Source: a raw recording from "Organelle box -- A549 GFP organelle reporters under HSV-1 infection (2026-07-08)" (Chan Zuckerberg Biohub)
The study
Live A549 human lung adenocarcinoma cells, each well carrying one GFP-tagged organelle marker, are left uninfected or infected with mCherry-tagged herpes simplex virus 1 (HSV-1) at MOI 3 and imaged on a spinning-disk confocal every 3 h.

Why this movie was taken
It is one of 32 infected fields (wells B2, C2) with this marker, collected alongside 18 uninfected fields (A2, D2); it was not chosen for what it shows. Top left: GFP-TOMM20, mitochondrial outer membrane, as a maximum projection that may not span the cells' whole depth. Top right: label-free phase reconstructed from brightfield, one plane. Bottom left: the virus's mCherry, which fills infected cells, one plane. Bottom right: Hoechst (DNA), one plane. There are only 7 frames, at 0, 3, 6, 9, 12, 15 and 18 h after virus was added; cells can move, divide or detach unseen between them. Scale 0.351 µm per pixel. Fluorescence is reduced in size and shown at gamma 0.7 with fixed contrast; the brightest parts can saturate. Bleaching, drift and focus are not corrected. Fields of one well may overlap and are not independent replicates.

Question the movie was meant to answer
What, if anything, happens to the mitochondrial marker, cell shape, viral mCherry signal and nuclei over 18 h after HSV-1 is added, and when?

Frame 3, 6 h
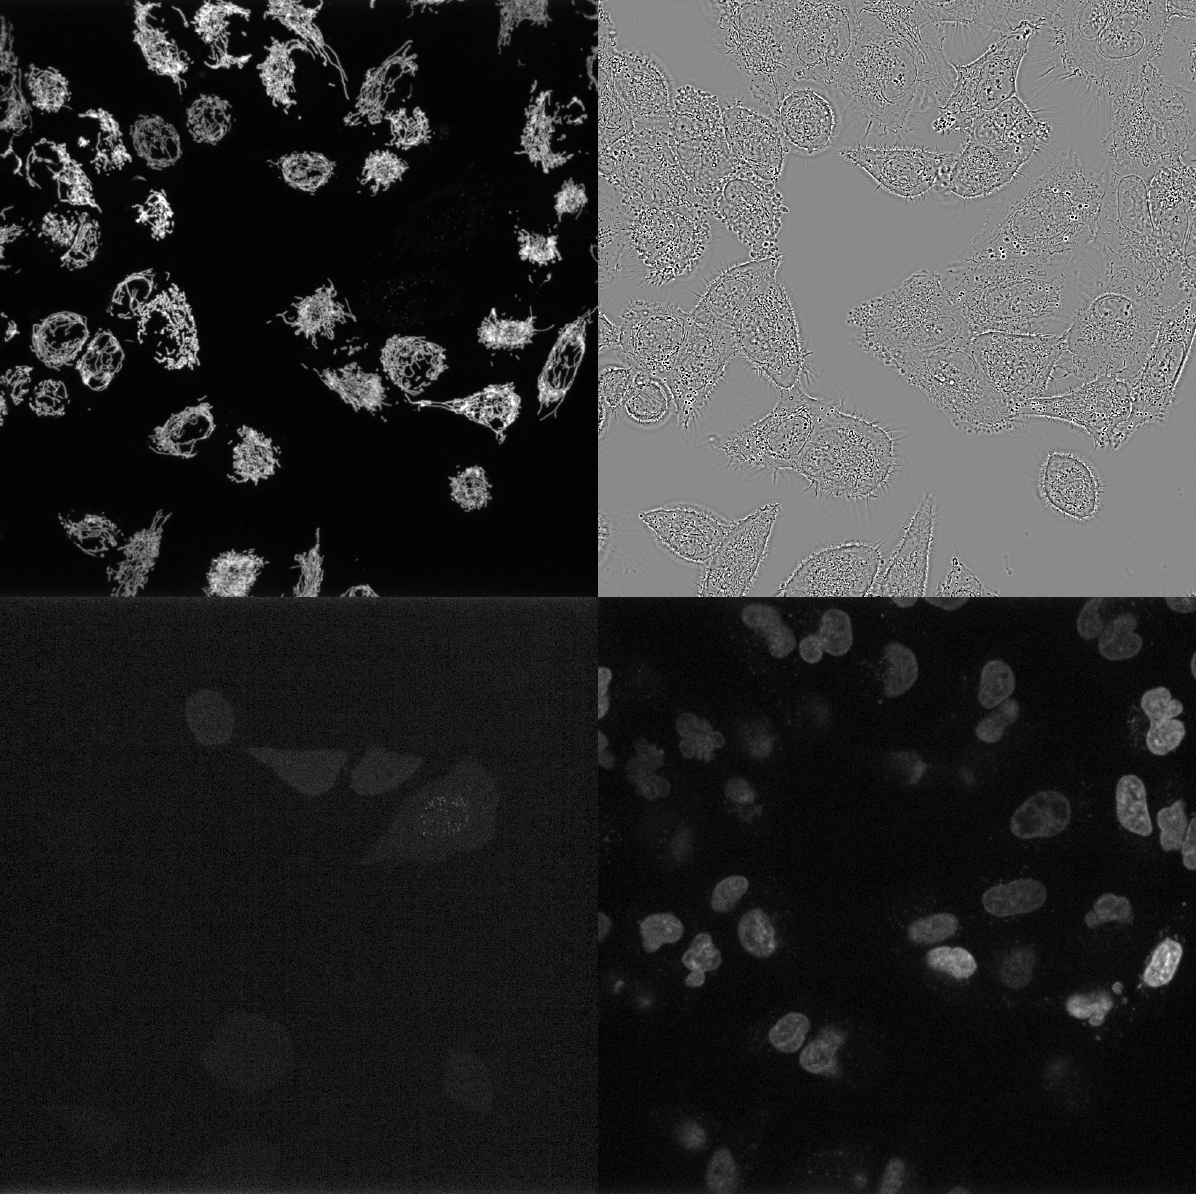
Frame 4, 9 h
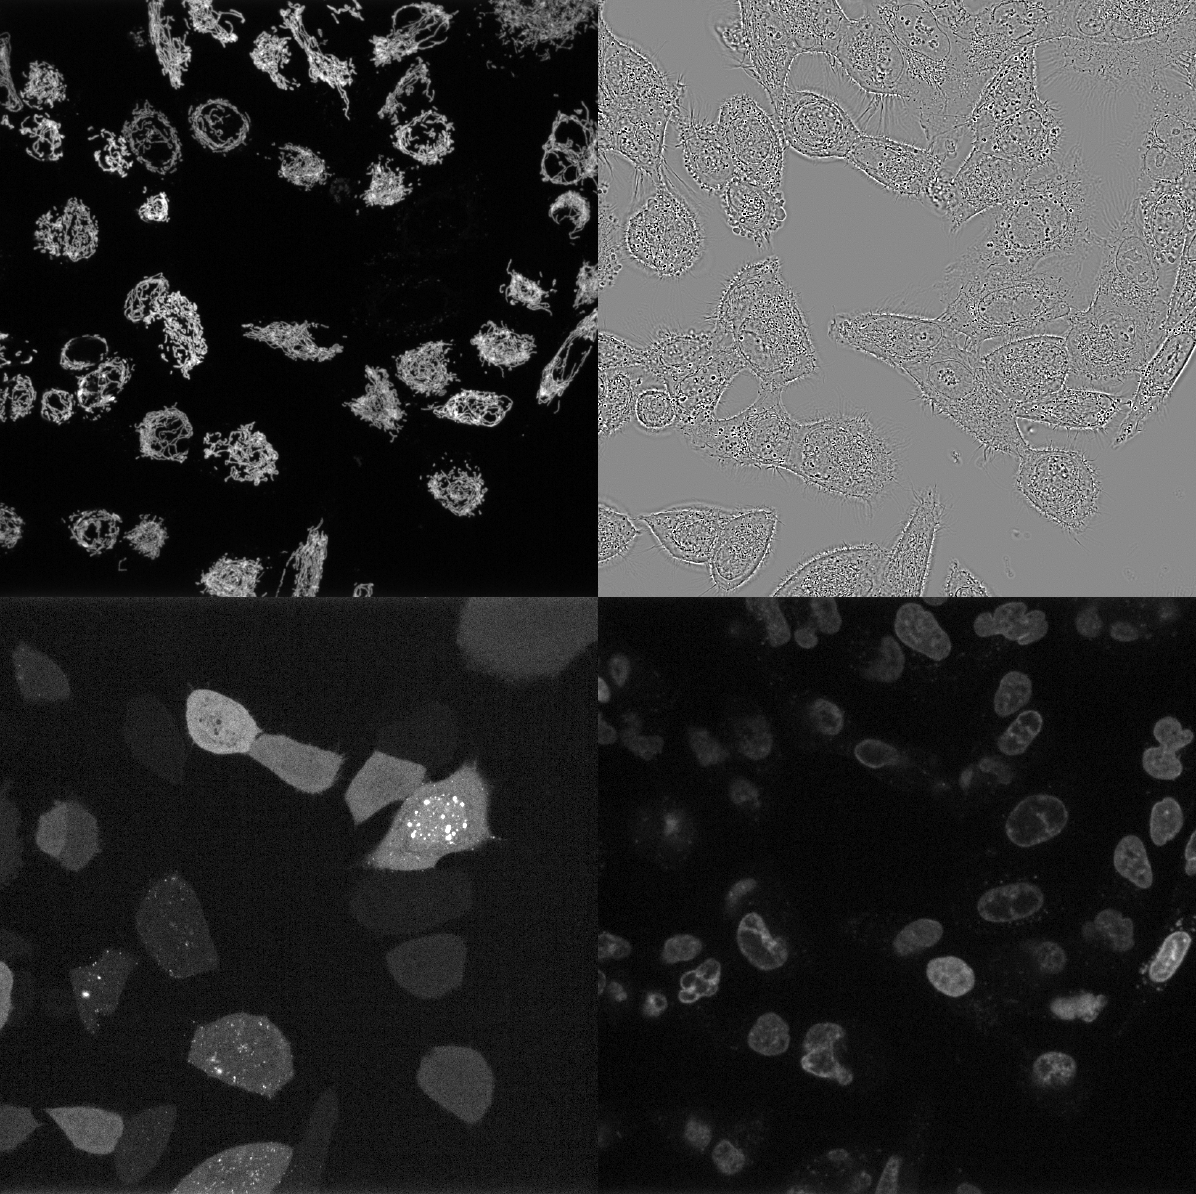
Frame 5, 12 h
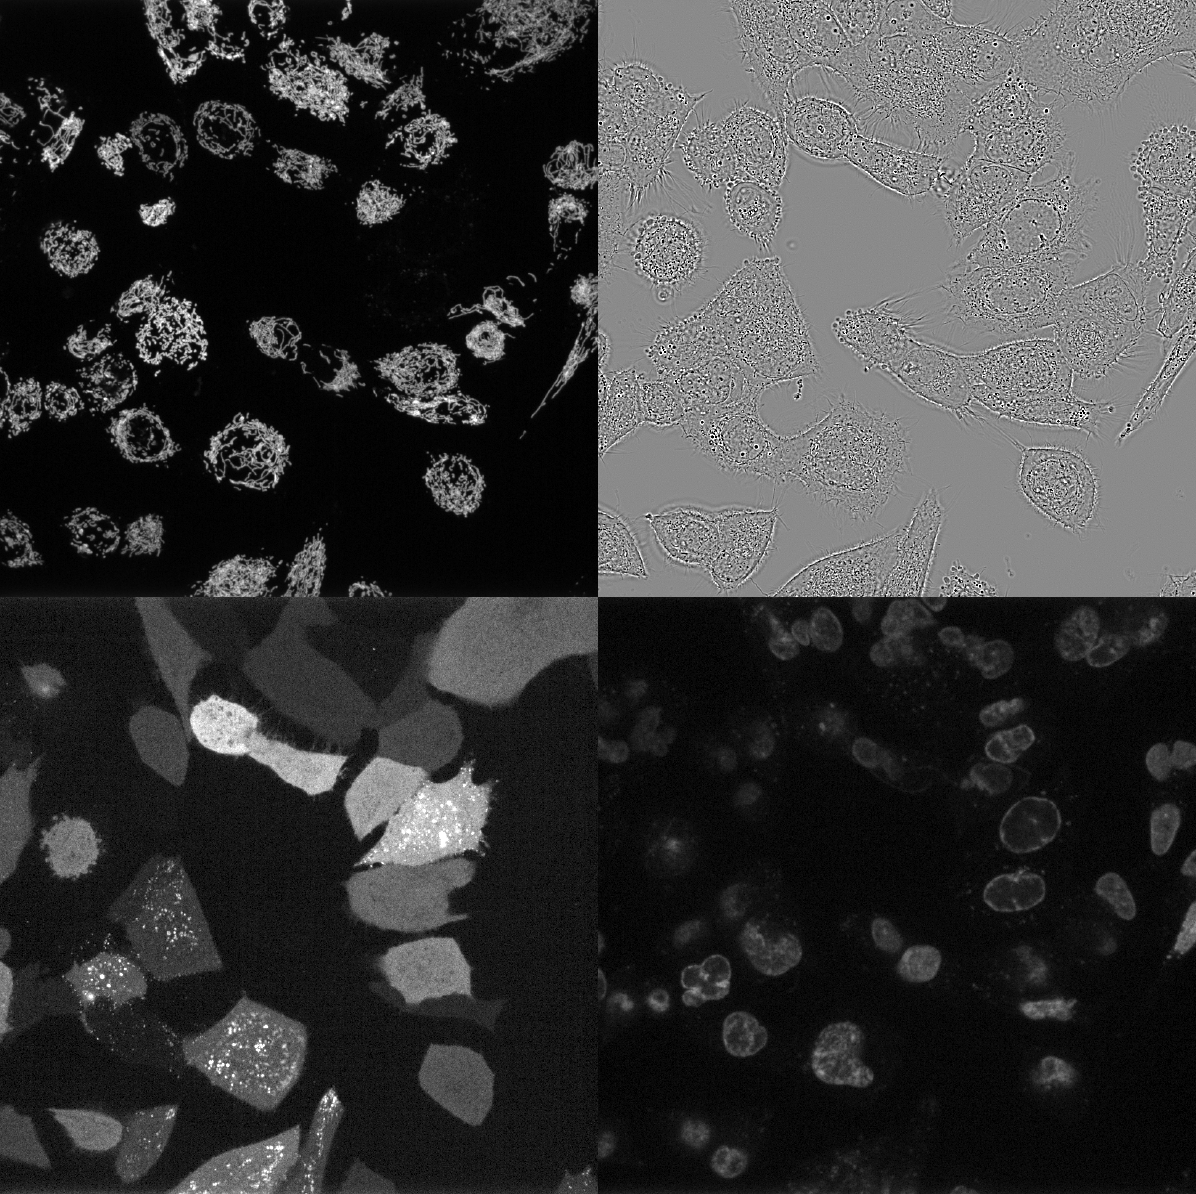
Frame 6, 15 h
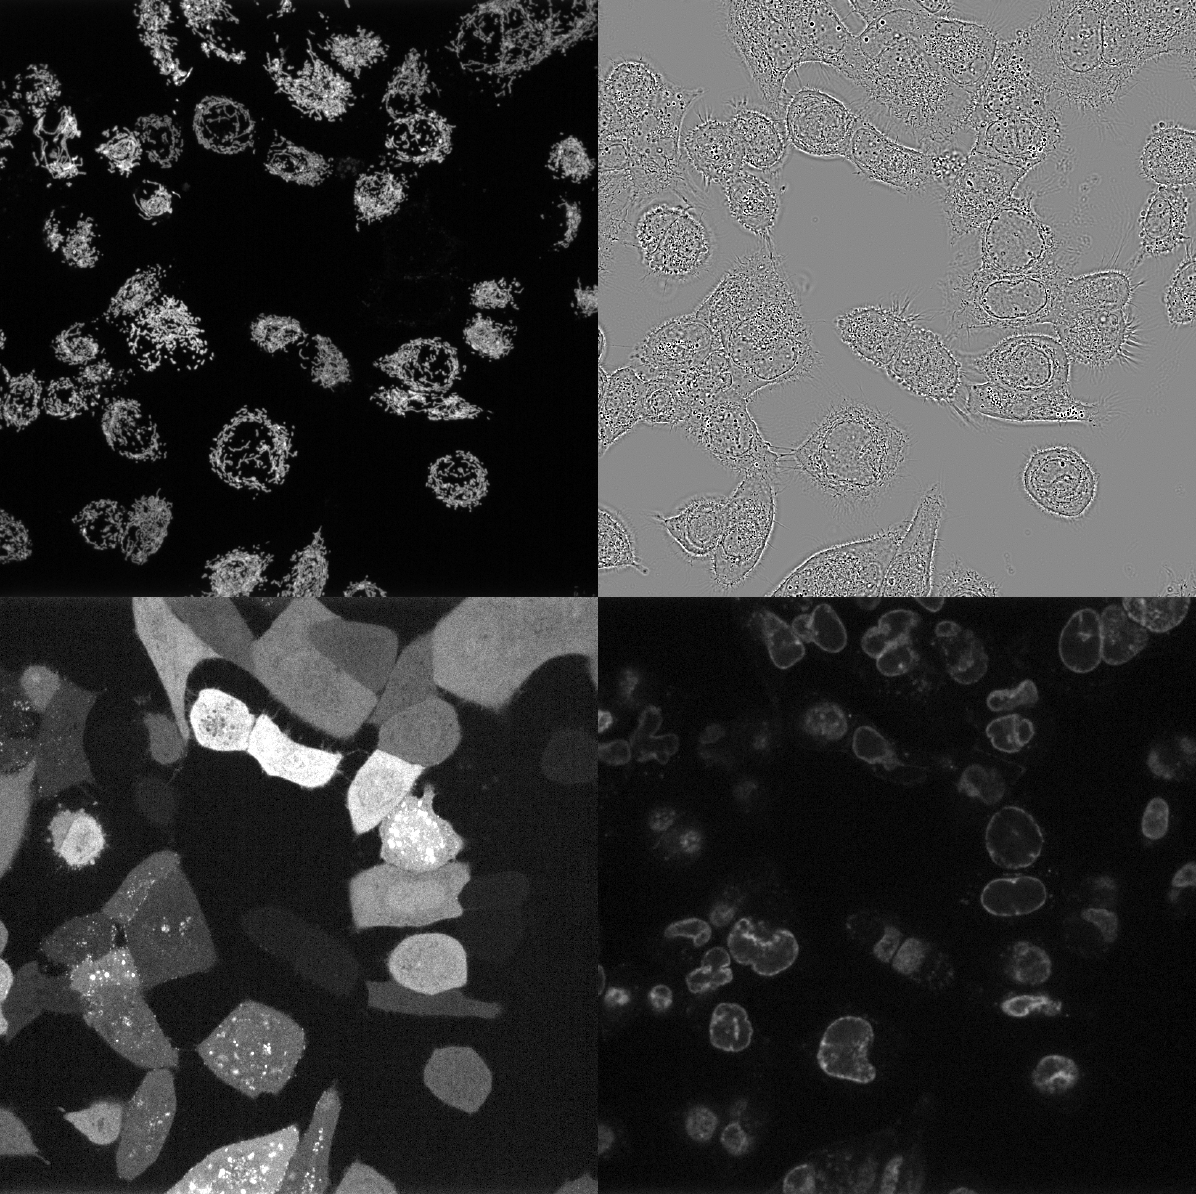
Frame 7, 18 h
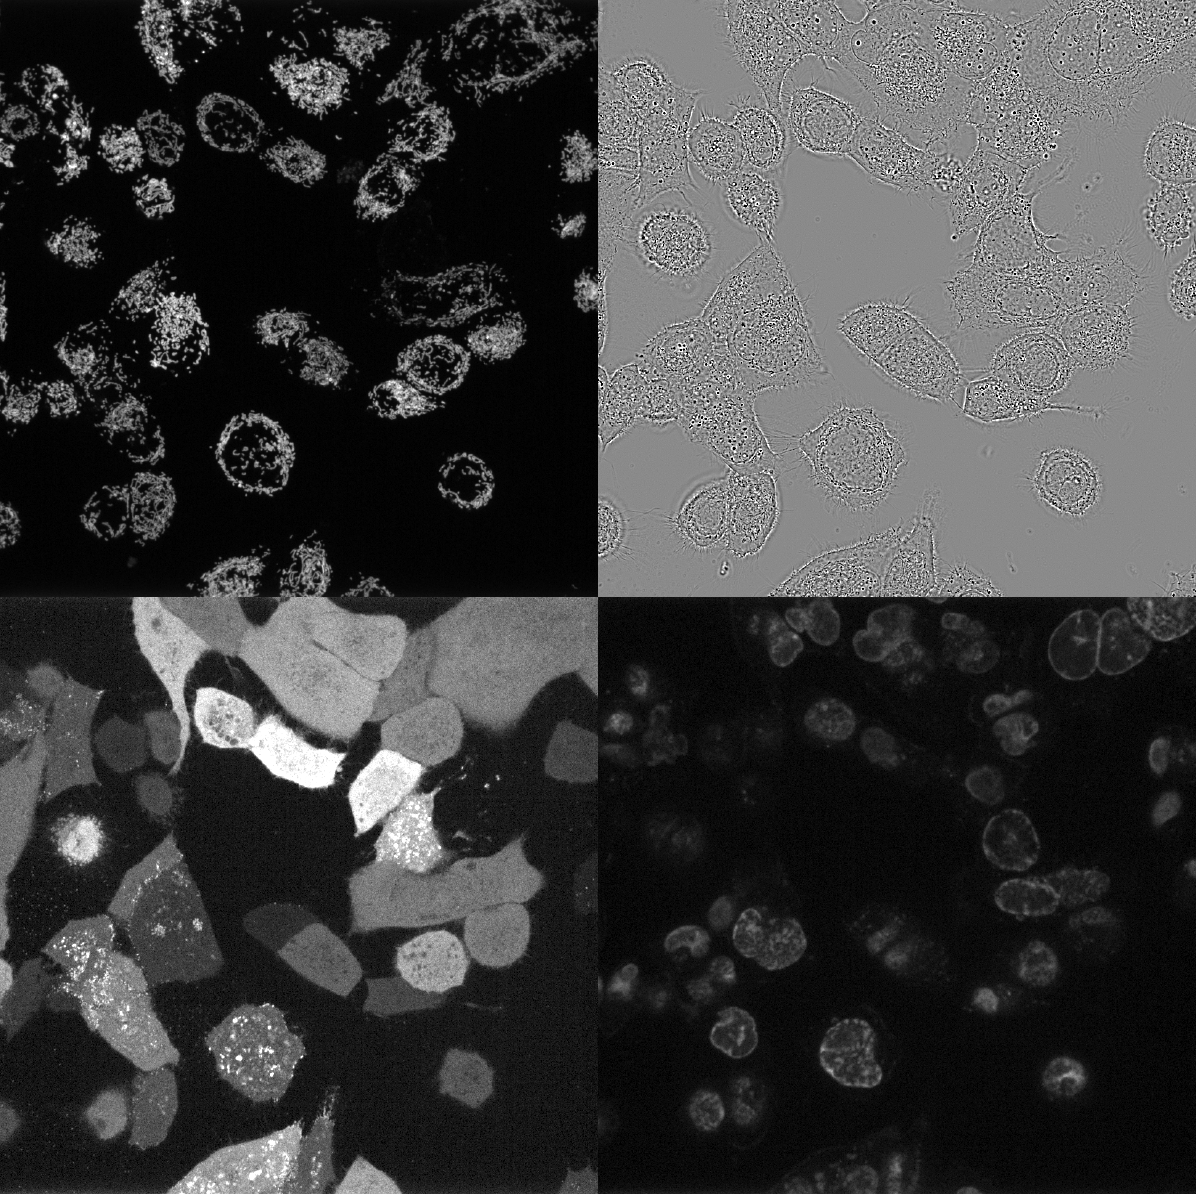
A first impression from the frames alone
MCherry bodies appear within the nuclear outline, grow, then occupy the cytoplasm. Seen: faint puncta lie within the nuclear outline at 6 h, are large and bright at 9 h, and extend into the cell's tips from 12 h. Host DNA thins and marginates over the same interval. Inference: nuclear assembly or aggregation followed by export could give this order. Lysosomal mCherry lying over the nucleus is an alternative, since one plane cannot place puncta in depth. The cell is an early starter, so it gives an unusually complete sequence.

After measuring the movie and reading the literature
Red viral dots: nucleus first in two cells
In one early-infected lung cell the herpesvirus's red label gathers into dots within the outline of the nucleus, which enlarge by 9 h before similar dots become as common in the cytoplasm; only 2 of 6 dot-forming cells followed showed this nucleus-first order, and most infected cells formed no such dots.

What could not be tested comes first. The archive holds one mCherry slice, so depth relative to the nuclear envelope is unknown; the record does not name the tagged protein; and frames 3 h apart cannot show export.

What is seen is robust in one cell. mCherry is undetectable at 3 h. At 6 h a faint haze carries fine dots, 17 inside the Hoechst outline and none in twice that area of cytoplasm; looser thresholds give 22 to 0 and 28 to 1. At 9 h the dots have become bodies up to 7.6 um2, 34 inside against 7-8 small ones outside, with none in the 3 um just beyond the nuclear edge. By 12 h the two compartments are equal, and dots reach the cell tips. Host DNA thins and moves to the rim meanwhile. Later frames saturate. One low fixed threshold at 9 h favoured the cytoplasm, 34 to 41, but it lies near the noise.

The data shown could mislead in four ways. A single plane can place a vesicle over a nucleus; the empty ring argues against it without excluding it. Gamma and saturation limit body sizes. Channel misregistration is about 1 pixel at 9 h. Bleed-through is excluded by uninfected wells. The maximum projection affects only the GFP panel, not used here.

The behaviour is uncommon. An automatic census, which misses some visible cases, found at least two nuclear spots in 3 of 22 red nuclei at 9 h here, 2 of 33 at 12 h in field_C_2_8, and 0 of 42 at 12 h in the two B2 fields. By eye, field_B_2_15 has a few small nuclear dots. Of six dot-forming cells followed, two are nuclear-first, two show both kinds in their first spotted frame, one is cytoplasmic-first, and one stays mainly nuclear. So 'nuclear assembly then export' is a description of two cells, not of the infection.

The most likely cause, inferred, is accumulation of a tagged viral structural protein in the nucleus. Tagged VP26 does this from 6 h, to a degree set by tag and cell type, with capsid dots in the cytoplasm (PMC3432071), and VP26-mCherry has been filmed in chromatin-poor nuclear regions (PMC8673650). Against a simple capsid tag, most infected nuclei stay smooth. Against a specific chromatin position, Hoechst at the bodies is inconsistent, and dark phase counterparts appear in one cell at one time. What is left as new is small: the order followed within living A549 cells, in two of them. Naming the construct would settle most of it.

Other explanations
1. Vesicles or lysosomes over the nucleus: about 0.08 for the 6-9 h bodies. For: single plane; mCherry resists acid (established knowledge). Against: 0 of 17 spots outside the nucleus at 6 h; empty ring at 9 h. About 0.4 for the later cytoplasmic puncta, which cluster beside the nucleus in other cells.
2. Free mCherry, or a non-capsid viral fusion, entering replication compartments or aggregates: about 0.25. For: diffuse fill; many cells without bodies; lobes filled with red in field_C_2_8. Against: compact 0.5 um2 dots within diffuse signal at 6 h.
3. Bleed-through, noise or channel misregistration: <0.02. Uninfected Hoechst nuclei give no red spots; offset about 1 pixel at 9 h.
4. Nuclear and cytoplasmic puncta are independent, no export series: about 0.55. For: of 6 dot-forming cells followed by eye, 2 are nuclear-first (lead; bottom cell of field_C_2_8), 2 have both kinds in their first spotted frame (main, near 226,456 and 102,385), 1 is cytoplasmic-first (main, near 160,340), 1 keeps mainly nuclear bodies to 18 h (multinucleate, field_C_2_8). Against: the clean order in the first two.

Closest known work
Nearest: PMC3432071 (opened), HSV-1 with fluorescent VP26. Same: nuclear aggregates from about 6 h (GFP tag: 25% of nuclei at 6 h, 70% at 10 h; mRFP fewer and later), varying with cell and tag, plus cytoplasmic capsid dots. Differs: fixed, mostly Vero cells with a known construct; not one live cell followed. Left as new: only the same-cell order in live A549, in 2 cells, with an unknown construct.
PMC8673650 (opened): HSV-1 VP26-mCherry with Hoechst, live Vero, 4, 8, 12 h. Same: capsid signal in chromatin-poor nuclear regions as chromatin marginates. Differs: single-capsid motion over seconds, no 18 h sequence; the passages read do not describe large bodies.
PMC12716837 (opened): eYFP-VP26 nuclear and juxtanuclear capsids, U2OS at 16 h, cryo-preserved.
PMC6832731 (abstract only): chromatin margination and capsid localisation.
PMC3931630 (abstract only): mCherry cleaved from a lysosomal fusion.

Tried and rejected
First masks failed at 15-18 h; corrected in a check, but saturation still prevents a claim. Fixed low threshold gave 34 vs 41 at 9 h, against confinement, explained above. Local Hoechst at bodies: rotation null 0.30, 0.98, 0.71 and Spearman -0.13, 0.19, -0.08, no consistent relation. Phase match: lead cell at 9 h only (74.7 vs 92.0 +/- 7.1, p about 0.01); not at 6 h (p 0.45), weak at 12 h (0.056), none in field_C_2_8; the best image correlation was at a 2-pixel shift, 0.28-0.29, vs 0.15 unshifted. The nucleus census is conservative and misses visible positives (0 of 19 in field_C_2_8 at 9 h, where bodies are visible in the multinucleate and bottom cells; lead cell missed at 6 h), and one of its hits (main, 172,353 at 12 h) may be overlying cytoplasmic dots. It also checks uninfected nuclei red per frame, none with spots. Punctate intensity not used (saturation).

